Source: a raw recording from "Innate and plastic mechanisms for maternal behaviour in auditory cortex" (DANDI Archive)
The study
The authors image calcium in excitatory or inhibitory neurons of the auditory cortex of female mice while playing tones, recorded pup distress calls and calls morphed in tempo. They ask how much of the cortical sensitivity to pup calls is innate and how experience with pups and oxytocin shape it.

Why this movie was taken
It is one of many recordings following virgin females before and during co-housing with a mother and litter; it was not chosen for what it shows. Mouse NV36 (C57BL/6) was imaged in vivo when she had just begun to retrieve pups. Prototypical pup calls (those with the most common interval between syllables) were played, but sound times are not stored. One grey panel shows two-photon imaging of a calcium indicator in excitatory neurons; a cell brightens as calcium rises with firing. The clip lasts 58.62 s (230 frames, about 0.26 s apart), taken from raw frames 691-924 of 1220. A running mean of 5 frames (1.3 s) and slight spatial smoothing blur fast changes; fine flickering grain is photon noise. Contrast is fixed; motion and bleaching are uncorrected. The authors note mirror alignment problems in this session. Scale is not recorded; the picture may be rotated or mirrored.

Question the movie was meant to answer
Do excitatory neurons in this field change brightness while prototypical pup calls are played, and if so which cells and when?

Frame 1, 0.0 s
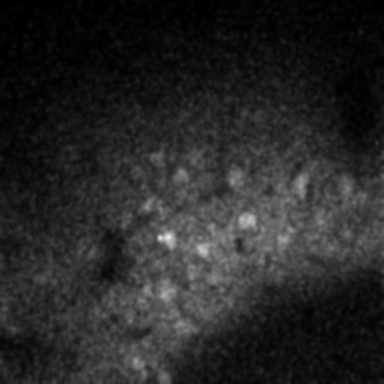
Excitatory neurons of the auditory cortex fill this field, their cell bodies set in neuropil, a dense mesh of dendrites and axons that also carries indicator and gives the diffuse glow between them. When such a neuron spikes, voltage-gated channels admit calcium, the indicator binds it and the soma brightens, then dims over roughly a second as pumps and exchangers clear the ion. Sound reaches these cells through the auditory thalamus and recurrent cortical connections, while local inhibition usually keeps responses brief and sparse. The experiment asks whether prototypical pup calls, with their common syllable interval, drive particular cells in a female just beginning to retrieve pups.

At this moment most labelled neurons are probably near rest. About a dozen somata stand modestly above the neuropil, and a few are clearly brighter, including a rounded cell near the middle of the lit tissue and a compact pair-like spot beside it. A single frame cannot tell recent firing from high indicator expression or a well-focused soma. Small dark gaps among the cells are probably capillaries or other vessels in cross-section; the broad dark margins probably reflect vessel shadow or the reported mirror misalignment, so silence there says nothing about the neurons.

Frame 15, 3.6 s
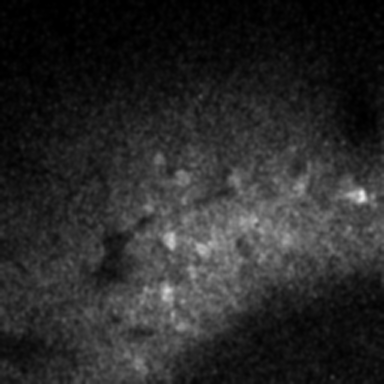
One excitatory neuron near the edge of the lit tissue, beside a dimmer soma that stays dim, has probably just fired a burst. It was indistinguishable from neuropil at 3.1 s and is the brightest object by 3.6 s, with a short tapered extension that may be a calcium-filled dendrite. Such a steep rise despite the running average suggests strong calcium entry through voltage-gated channels. Its neighbours do not rise with it, so the activity looks sparse. Whether a pup call drove it is unknown without sound times.

The rounded central neuron fades gradually, and the pair-like spot loses its small partner early. Calcium clearance could explain both, but a dark, probably vascular branch comes into view over the same seconds and cell outlines change, so a slight focal shift probably contributes. The surviving member of the pair and a soma deeper in the lit band brighten modestly toward the end, too little to call firing with confidence.

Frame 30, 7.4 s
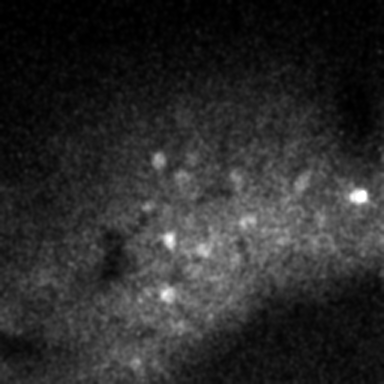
Several excitatory neurons probably fire nearly together late in this interval. A rounded soma at the dim border of the labelled tissue, lost in neuropil until about 6.7 s, stands out clearly by 7.4 s. The soma deeper in the lit band brightens at the same time, and the pair's survivor, bright at 4.1–4.9 s and then weaker, recovers by 7.2 s. The neuropil glow also climbs across the whole field, as expected if many axons and dendrites are active, yet most other somata change little, so only a subset probably spikes. Thalamic or recurrent input could be shared by these cells. A call could be the trigger, but so could spontaneous activity or a small movement, because the tissue jogs sideways by about a tenth of a soma width near 6.9 s.

The edge neuron peaks near 4.6 s, loses at least a quarter of its signal by 6.1 s and regains most of it by 7.2 s. That dip and recovery favour two bouts of spiking over one brief burst or a single slow clearance. The pair's survivor peaks and dips with it, which suggests some common drive. The edge cell's tapered extension does not persist, weakening the dendrite reading.

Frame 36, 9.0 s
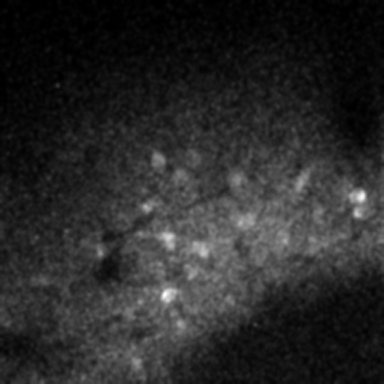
A second excitatory neuron, touching the long-active edge cell, probably fires as that cell quiets. The newcomer blends into the neuropil at 7.2 s, rises steeply from 7.4 s, peaks around 8.4–8.7 s and is already falling at 9.0 s. The edge neuron meanwhile dims steadily, as expected if spiking slows and pumps and exchangers clear its calcium. Staggered activity in adjacent cells could reflect different inputs, or local inhibition limiting how many fire together, but one pair cannot show this.

The border soma completes a transient over the same seconds: it keeps brightening to a peak at about 7.9 s, then loses nearly half its signal by 9.0 s without changing place, which fits a burst followed by clearance. The deeper soma peaks near 8.4 s, and the neuropil glow is at its strongest around 7.7 s before it subsides, so a brief wave of activity probably passes through much of the local network. Focus remains a rival for the weaker changes, since the dark vascular branch looks longer, a small bright spot emerges beside the vessel and a thin process appears next to the pair's survivor. No call can be assigned as the trigger.

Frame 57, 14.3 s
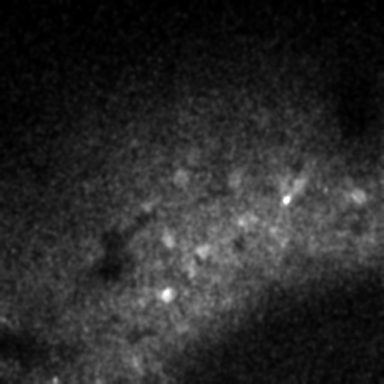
The edge neuron probably fires a second time. Its calcium signal falls to a faint glow by 10.8 s, turns up at about 11.5 s, peaks near 12.5 s and is less than half its peak by 14.3 s. A rise over about one second followed by a decay over one to two fits renewed spiking and then calcium clearance. The cell keeps its outline and position throughout, so a shift in depth explains the sequence poorly. The deeper soma swells modestly with it, near 12.3 s, and the neuropil glow rises at about 11.8 s, so a weak shared drive is possible. The touching neighbour instead fades by about 9.7 s and stays dim, so those two cells do not repeat together.

By 14.3 s a compact, intense spot appears at one end of the elongated cell, where only a faint speck was present at 13.3 s. It is smaller than most somata, so it could be an active process or a small cell, or a structure newly brought into focus. The deeper soma stays bright between these swellings, at roughly twice its level of the first seconds, so resting fluorescence alone cannot account for it; repeated or sustained firing is more likely. Neither event can be tied to a call.

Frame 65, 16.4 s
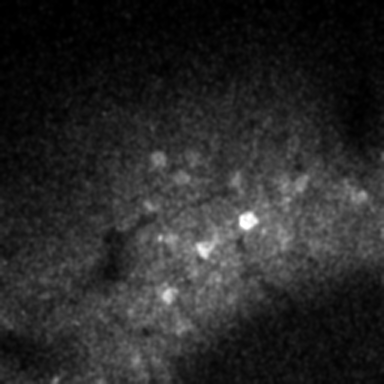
At least one excitatory neuron, in the middle of the lit tissue, probably fires a strong burst at the end of this interval. Its soma is modestly bright up to 15.6 s, gains slightly by 16.1 s and becomes the brightest cell by 16.4 s. Despite the running average, that last step is steep, and the cell was already visible in the same place, so rapid calcium entry explains it better than focus alone. A nearby triangular soma, perhaps pyramidal, brightens from 15.6 to 16.1 s, and a rounded one at the dim border emerges by 16.4 s. Several neighbours barely change, so shared input may be recruiting a subset.

The thin dark vascular line lengthens and a tiny spot appears over the same seconds, so refocusing could contribute to the two weaker rises. The compact spot by the elongated cell fades gradually after 14.6 s, consistent with calcium clearance or drift. The deeper soma also dims somewhat. A call remains only a possible trigger.

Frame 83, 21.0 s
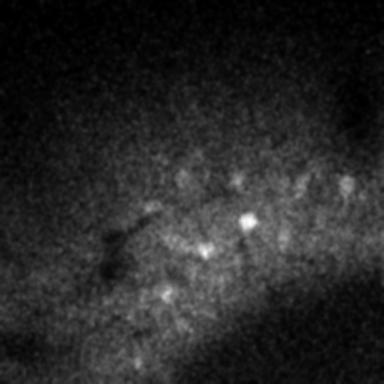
The central excitatory neuron carries its burst to a peak around 17.2–17.9 s, where display saturation hides the true height, then loses calcium signal gradually but is still the brightest cell at 21.0 s. A decline over some three seconds outlasts the running average, so spiking probably tapers off while pumps and exchangers clear the ion. The triangular soma is bright by 17.2 s, peaks near 17.7 s and declines slowly from then on, reaching half its rise only at about 21 s. The dim-border soma peaks at 17.2 s and is largely gone by 19.5 s, and the edge neuron adds a small rise near 16.6 s. Their nearly simultaneous onsets but different durations suggest partly shared input to cells that differ in firing.

As these fade, the dim soma flanking the edge neuron, quiet until now, more than doubles its signal above neuropil from 18.7 s, peaks near 20.0 s and is falling again by 21.0 s, while the edge neuron stays dim. Firing followed by clearance is likely. Its outline changes as it brightens and the deeper soma becomes fainter and irregular, so a small shift in depth may add to these later changes. No call can be assigned.

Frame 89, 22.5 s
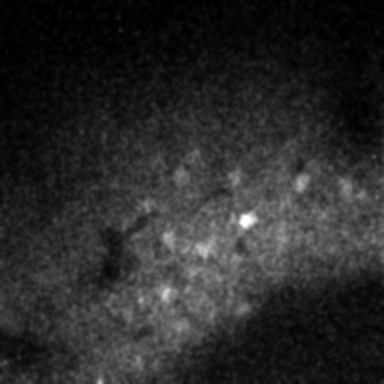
The central excitatory neuron stops losing calcium signal and stays the brightest cell through 22.5 s, with its core slightly brighter near 21.8 s than at 20.5 s. Clearance alone should have kept dimming it, so some continued or renewed spiking is likely, although near-saturated display makes small changes hard to judge. The triangular soma instead fades steadily from 21.2 s, as expected if its firing has ended and pumps and exchangers are removing the ion. The two cells, which rose together earlier, now clearly part company. The soma flanking the edge neuron also keeps dimming, completing its own short rise.

The other changes look more like a shift in depth than firing. A second dark, probably vascular segment appears near the central neuron by 22.3–22.5 s, an elongated soma toward the tissue edge becomes more compact and distinct, and a diffuse patch beside the triangular soma resolves into a rounded cell. The deeper soma barely changes. No call can be assigned.

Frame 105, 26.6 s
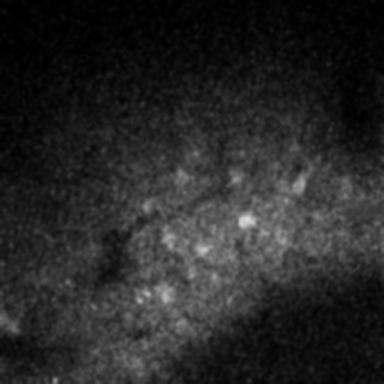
The central neuron probably has a second, weaker bout of spiking. It dims to 23.3–23.8 s, brightens again by about a quarter to 25.6–26.1 s and weakens by 26.6 s, while staying the brightest cell. Near 25.1 s a compact spot at the end of an elongated soma and a tiny spot beside the central neuron also brighten and fade within about two seconds, and the neuropil glow rises slightly, so small processes may be active in the same moment. A wider section through the soma is the rival reading, but the fine texture of the surrounding tissue is close to its usual pattern at 25–26 s, which argues against an unusual depth.

The triangular soma becomes a small ring with a darker middle by 24.6–25.3 s, as expected where the optical section crosses a nucleus that excludes the indicator; its calcium has fallen, and the ring needs no firing. Two small spots beside the deeper soma and an elongated structure at the field margin emerge late, either active or newly in focus. No call can be assigned.

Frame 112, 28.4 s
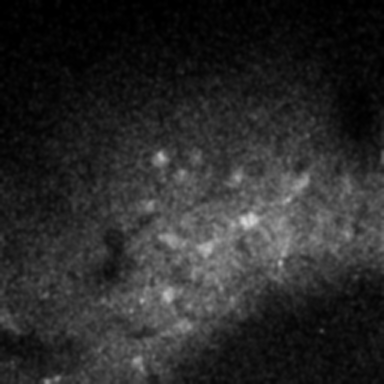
One excitatory neuron in the dimmer border tissue probably fires near the end of this interval. Its rounded soma blends into the neuropil through 27.9 s, is clear by 28.2 s and brighter still at 28.4 s, in the same place as the border soma seen before, while two somata close by barely change. So steep and local a rise despite the running average favours rapid calcium entry during spiking. The neuropil glow climbs across the field at the same moment, which suggests that a wider volley of input reaches the tissue although few somata respond to it.

The tissue also jogs sideways by about a tenth of a soma width near 28.4 s, so movement may accompany or distort the event. By 28.4 s the elongated soma, slimmer from about 27.6 s, appears continuous with a thin process running toward the central neuron, and fine strands and a tiny spot emerge at the tissue margin. These could be dendrites and axons filling with calcium or newly sectioned; the frames do not separate the two. The small spots beside the deeper soma weaken. The central neuron stays among the brightest without a clear new peak and remains above its level before its earlier burst, so slow clearance or continued low firing is more likely than high resting fluorescence. No call can be assigned.

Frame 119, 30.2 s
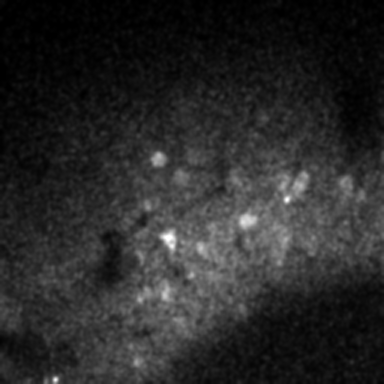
The border neuron probably completes a calcium transient. Its soma brightens to a peak around 28.9–29.2 s, then dims through 30.2 s while keeping a crisp, round outline. A cell leaving focus should blur, so this fits a short burst followed by clearance and strengthens the earlier firing reading.

As it fades, the pair's survivor, the roughly triangular soma beside the vascular branch that was active in the first seconds, becomes the brightest cell. Only a dim patch and its small companion speck mark the place at 29.2 s, but the soma is clear by 29.7 s and stronger by 30.2 s, at the same position as before. Rapid calcium entry during spiking is likely, about one second after the border cell. The central soma and the soma flanking the edge neuron also rise modestly, peaking near 29.7 s, so this looks like a staggered group event.

The compact spot at the end of the elongated soma brightens again, as it did at 14.3 s. The vascular branch looks longer as it did then, but its contrast varies no more than the grain of nearby tissue, so a returning focal plane is not established and repeated activity in a small process or cell is as likely. No call can be assigned.

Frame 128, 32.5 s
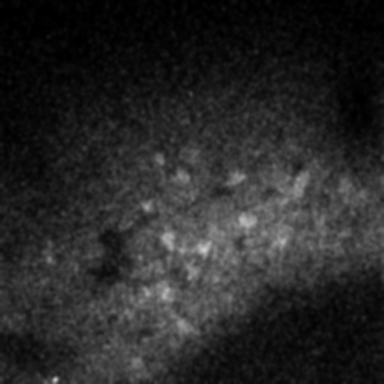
The recently active excitatory neurons are probably returning toward rest as spiking stops and calcium is cleared. The soma beside the vessel peaks near 30.5 s, then dims steadily to a modest glow by 32.5 s, supporting a transient after its earlier rise. The border soma also continues to fade; its outline looks smaller and irregular from 31.7 s, as expected when a weak signal sinks into the grain. The central neuron loses nearly a third of its signal over the same two seconds and approaches its level before the 16 s burst, so its long tail of raised calcium is nearly over.

The triangular soma between these two cells, the one that fired near 16–17 s, brightens slightly and by 32.5 s is among the brightest only because the others have dimmed. Weak firing is possible, but its outline changes and a faint strand appears beside it, while another soma in the dimmer tissue turns wedge-shaped and the vascular gap broadens, so a small shift in depth explains these at least as well.

The compact spot fades by 32.3 s, about when the cells do, which fits calcium clearance in an active structure. No call can be assigned.

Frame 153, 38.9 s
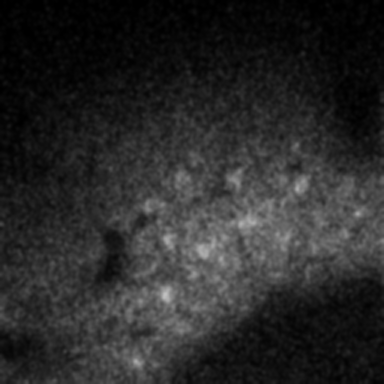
The excitatory population stays sparsely active, with no broad recruitment. The clearest candidate for firing is the small soma touching the edge neuron, silent since its burst near 8 s. It is lost in neuropil until 37.6 s, appears by 38.1 s and is a compact bright spot at 38.7–38.9 s, at less than half its earlier strength, while the edge neuron beside it stays dark. A short burst in one cell is likely, and it shows again that the two neighbours need not act together.

The deeper soma, toward the tissue margin below the triangular one, is compact at 34.6 s, weaker at 35.8–36.9 s, and rises from 37.9 s to become one of the brightest cells by 38.9 s. The triangular soma dims until about 36.6 s and recovers over the same two seconds. Both changes are modest; renewed spiking is possible, but outlines sharpen with each rise, so refocusing could contribute.

The central neuron remains visible through 37.9 s, then fades and turns irregular by 38.9 s. Falling calcium may contribute, but the dark vascular branch seems to shorten in the same second, so a slight change of depth is also possible. No call can be assigned.

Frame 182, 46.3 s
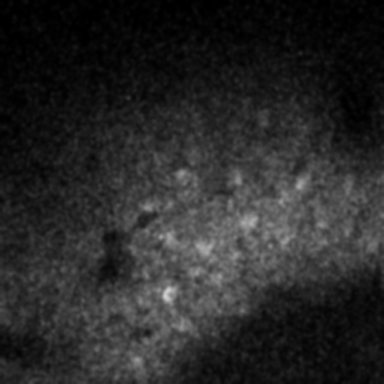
One excitatory neuron in the dim border tissue gives one of the clearer calcium transients of the recording, probably from a short burst of spikes. Its soma is barely distinguishable at 39.7 s, clear by 40.2 s, brightest at about 41 s, half gone by 42.8 s and almost lost by 45.1 s. Nearby somata change much less, so the rise is local, and the fall over a few seconds fits calcium clearance blurred by averaging. The vascular branch also lengthens as the cell appears, but stays distinct while it dims, so focus alone explains the sequence poorly. Just before this, the small soma touching the edge neuron fades by 40.2 s and the triangular soma peaks near 39.7 s, so several cells are active in turn rather than together.

The neuropil glow rises again around 43.3 s with only a faint rise in the edge neuron, so input or activity in fine processes need not recruit the visible somata strongly. The deeper soma weakens by 43.8–45.1 s and brightens again at 46.3 s, now as a crescent around a darker middle. Renewed spiking is likely, while the crescent suggests a section through a nucleus that excludes indicator, so a depth shift may contribute. The central neuron regains its outline at 40.2 s, supporting refocusing over falling calcium for its earlier fade. No call can be assigned.

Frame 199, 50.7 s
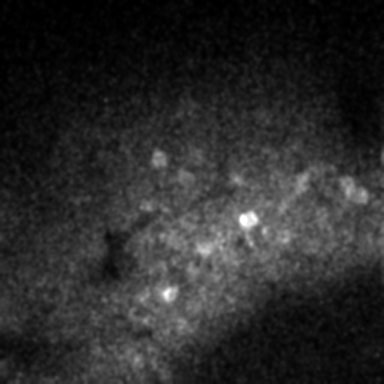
Several excitatory neurons probably fire nearly together at the end of this interval, the clearest joint activation since 16.4 s. The population changes little through 49.4 s. By 50.7 s the central neuron jumps to near saturation, the deeper soma near the tissue margin brightens, the rounded border soma emerges, and the edge neuron and the soma flanking it stand out. A rise this steep despite the running average suggests strong calcium entry during a burst in the central cell. The triangular soma gains only modestly from 49.7 s and several other somata barely change, so shared thalamic or recurrent input probably recruits a scattered subset. The neuropil glow climbs across the field over the same second, which fits a volley of input reaching many fine processes.

A thin process appears beside the central soma in the same step; it could be a calcium-filled dendrite or newly in focus. The tissue also jogs sideways by about a tenth of a soma width near 50.4 s, so the event may be linked to movement. In other mice, brief whole-body twitches occur both spontaneously and in response to sounds, and a subset of auditory cortical neurons is active with them (PMC13326863). A call, a twitch or spontaneous synchrony are all plausible triggers.

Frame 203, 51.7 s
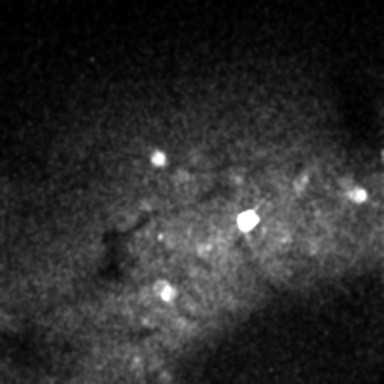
The joint activation strengthens, with at least three scattered excitatory neurons probably spiking nearly together. The central soma saturates by 50.9 s, while the border soma and the edge neuron brighten progressively through 51.7 s. The running average would spread a brief, shared calcium rise over about this long, so these ramps need not mean prolonged firing. The neuropil glow is raised by about a tenth across the field, peaking at 51.2–51.7 s, yet most other somata stay flat or dim slightly. Many fine processes thus probably carry the volley while only a selective subset of cells fires strongly, as in rat auditory cortex, where sounds typically drive high firing in under 5% of neurons at once (PMC2214813).

The vascular branch looks darker again, a tiny spot sharpens near it, and the central neuron's first process fades while a thin one emerges on its opposite side. Both are probably dendrites, filling with calcium or entering and leaving the section. The three somata keep brightening while these details come and go, so firing explains them better than focus. The deeper soma's core also reaches saturation, and a dim rounded neighbour emerges beside it, making focus harder to exclude there. The soma flanking the edge neuron fades, so its part in the 50.7 s activation was weak and short. A call remains only a plausible trigger.

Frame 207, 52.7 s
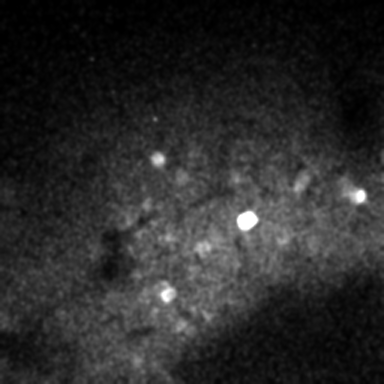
The jointly activated excitatory neurons begin to part company, with the border soma probably the first to stop spiking and clear its calcium. It dims steadily from 51.7 to 52.7 s yet keeps its round outline and position, which fits a falling signal better than blurring out of focus and supports the earlier reading of a brief burst. The edge cell holds its brightness, so it is probably still firing or clearing more slowly. The central soma stays saturated, which hides any decline, though its saturated area shrinks slightly.

The rest follows depth more than activity. The thin process on the central soma disappears by about 52.5 s, the vascular branch breaks up, the tiny spot near it fades, and the margin soma's dim neighbour weakens. The process could also be losing calcium, since thin dendrites generally clear it faster than somata, but this coincidence favours a shifting plane. No further neurons clearly join, so the activation stays sparse.

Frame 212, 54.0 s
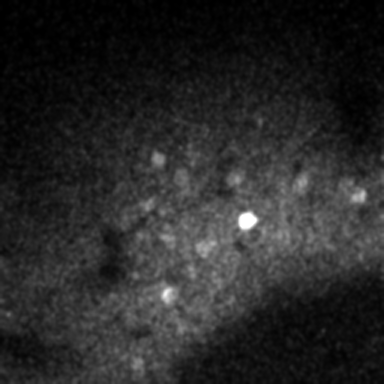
The joint activation is now winding down in all of its members, as spiking probably stops and pumps and exchangers clear calcium. The edge cell, which was still bright at 52.7 s, dims steadily to about half its peak by 54.0 s, roughly a second behind the border soma, which keeps fading in place. That lag suggests the edge cell fired slightly longer or later, though different calcium loads could also produce it. The central soma remains saturated, but its saturated area shrinks by nearly a third over the interval, so its calcium is probably falling too, from a far higher level or against continued spiking; the display cannot separate these.

The deeper soma near the margin stays bright to about 53.2 s, then drops by roughly a fifth and returns to a crescent around a darker middle, as at 46.3 s. Clearance is the simplest reading, and a changing section through the cell may add to it. Small dark gaps deepen near the central neuron, and two dim, rounded somata become more distinct without brightening much, as expected when the neuropil glow around them subsides. No neuron clearly starts firing.

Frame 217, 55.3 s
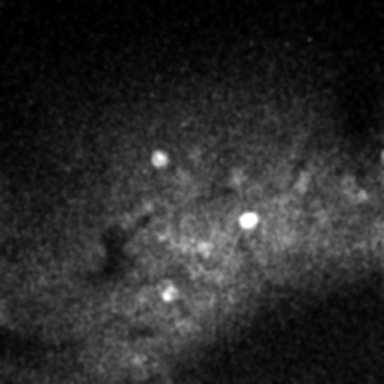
The border neuron probably fires a second burst, after having been the first member of the joint activation to fade. Its soma is at its dimmest around 54.3 s, then more than doubles in signal through 55.3 s in the same place, with a round outline that was already distinct. Renewed calcium entry therefore fits better than a cell simply coming into focus. The deeper soma near the margin turns up with it, regaining about a fifth of its signal between 54.8 and 55.3 s, and the neuropil glow rises again, so a second, smaller shared volley is likely. The edge cell does not join: it keeps dimming to a faint glow as its calcium is probably cleared, as expected if inputs or excitability differ among these cells. The central soma stays saturated over a slowly shrinking area, so no new burst is evident there.

The tissue jogs sideways by about a tenth of a soma width near 55 s and the vascular branch darkens, so movement accompanies this event and may alter the section slightly. The triangular soma looks like part of a patchy band at this moment, probably processes or cell edges. No call can be assigned.

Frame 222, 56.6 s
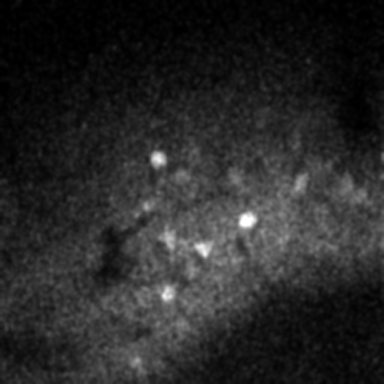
A second small group of excitatory neurons is active in sequence while the central neuron clears its calcium. The border soma peaks at about 55.8 s and is already falling by 56.6 s, so its second burst has ended; the deeper soma near the margin peaks with it and weakens. The triangular soma, lost in the patchy band at 54.8 s, more than doubles its signal from then to 56.3 s, regains its sharp corners and starts to dim. It has the position and shape it had during its strong burst near 17 s, so renewed firing is more likely than refocusing alone. Next, an irregular patch beginning to brighten beside the vessel by 56.6 s marks the soma that was active near 30 s. These successive onsets, about half a second to a second apart, could reflect a chain of recurrent excitation or separate inputs.

The central neuron's saturated core, already shrinking since 51.7 s, loses about half its remaining area from 55.5 s to 56.6 s, so spiking has probably slowed or stopped. A longer burst or a larger calcium load could explain why it lags the edge cell by several seconds. A dark, probably vascular gap deepens beside it, so a small change of section may add to the decline. No call can be assigned.

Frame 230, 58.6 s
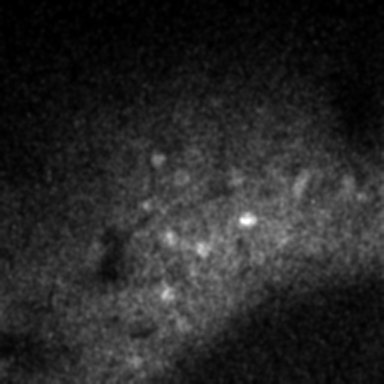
The excitatory neurons end the recording mostly clearing calcium. The border soma dims steadily to a faint disc by 58.6 s while staying in place, completing the fall from its second burst. The central neuron loses nearly all of its saturated core, as expected if spiking has slowed, but it also flattens, so a changing section may add to the decline.

The soma beside the vessel briefly runs the other way. The irregular patch of 56.6 s becomes a compact cell by 56.8 s, peaks around 57.3–57.6 s at more than twice its level of 56.3 s and fades by 58.6 s. It lies exactly where the same cell was active near 4.6 and 30.5 s, so a short burst followed by clearance is the likelier reading. It comes about a second after the triangular soma's peak and a second and a half after the border soma's. Focus remains a rival for part of it, because a thin, dark vascular line lengthens around its peak and a faint ring-shaped soma emerges beneath the central neuron. The triangular soma dims and rounds off as its own transient ends.

Activity thus stays sparse and staggered to the end, with no call assignable.

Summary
Excitatory neurons of auditory cortex receive sound-related input from the thalamus and from each other. Spiking admits calcium and brightens the soma; pumps and exchangers then clear the ion. Local inhibition usually keeps such firing sparse, although it is not visible here. Over the movie, about eight scattered neurons probably fired, several repeatedly at fixed positions, while most neighbours changed little. The edge neuron was active from about 3.3 to 9 s in two bouts, then near 12.5 s and 52 s. The border soma peaked near 7.9, 17.2, 29.2, 41.0, 51.7 and 55.8 s. Near 16.4–17.9 s the central neuron, the triangular soma and the border soma rose nearly together, then faded at different rates. The soma beside the vessel peaked near 4.6, 30.5 and 57.3 s, and the small soma touching the edge cell near 8.4 and 38.9 s. The strongest joint activation came at 50.7–51.7 s; the border and edge cells faded first, while the central soma stayed saturated over a shrinking area to about 57 s. The neuropil glow rose by up to a tenth across the field with several of these events. The tissue jogged sideways repeatedly, by about a tenth of a soma width, and returned within a second or two; no lasting drift accumulated, although brief depth changes may have altered some outlines.

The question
The movie answers this partly. Some excitatory neurons do change brightness, most convincingly the border soma (six clear peaks), the edge cell (4.6, 7.4, 12.5 and 52 s) and the central neuron (from 16.4 s and from 50.7 s). The soma beside the vessel (30.5 and 57.3 s), the triangular soma (17.7 and 56.3 s) and the small soma touching the edge cell (8.4 and 38.9 s) also rose and decayed in place. These rises were steep or local and decayed over seconds, as calcium transients do. The deeper soma near the margin and the compact spot are less certain. Without sound times, no rise can be called a response to pup calls; spontaneous or movement-linked firing fits as well. Dark margins and saturation hide further activity.

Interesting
1. The somatic rises cluster around the small sideways jogs of the tissue (near 3.3, 6.9, 11.3, 16.1, 28.4, 39.9, 50.4 and 55.0 s) and outlast them, whereas jogs near 20.7, 24.1, 35.3 and 46.1 s came with little or no somatic rise. Body twitches, or calls that evoke both twitch and firing, could explain this; sounds can trigger such twitches in other mice (PMC13326863). The coincidence is well supported, its cause unknown. Body video and sound logs would separate these.

2. Many jogs come 3.6–4.9 s apart, with a few longer gaps. A regular sound schedule or a spontaneous rhythm of movement could produce this. Confidence is low, with one short clip. The border soma alone shows no steady rhythm: its clear peaks are 4 to 12 s apart. Sound logs and silent controls would test this.

3. The central soma stays saturated for about six seconds, longer than its co-active partners, although its saturated area shrinks from 51.7 s. Sustained firing, a larger calcium load or strong indicator expression could explain this; expression alone is unlikely, since the cell is dim between events. Unsaturated imaging with targeted electrical recording would tell.

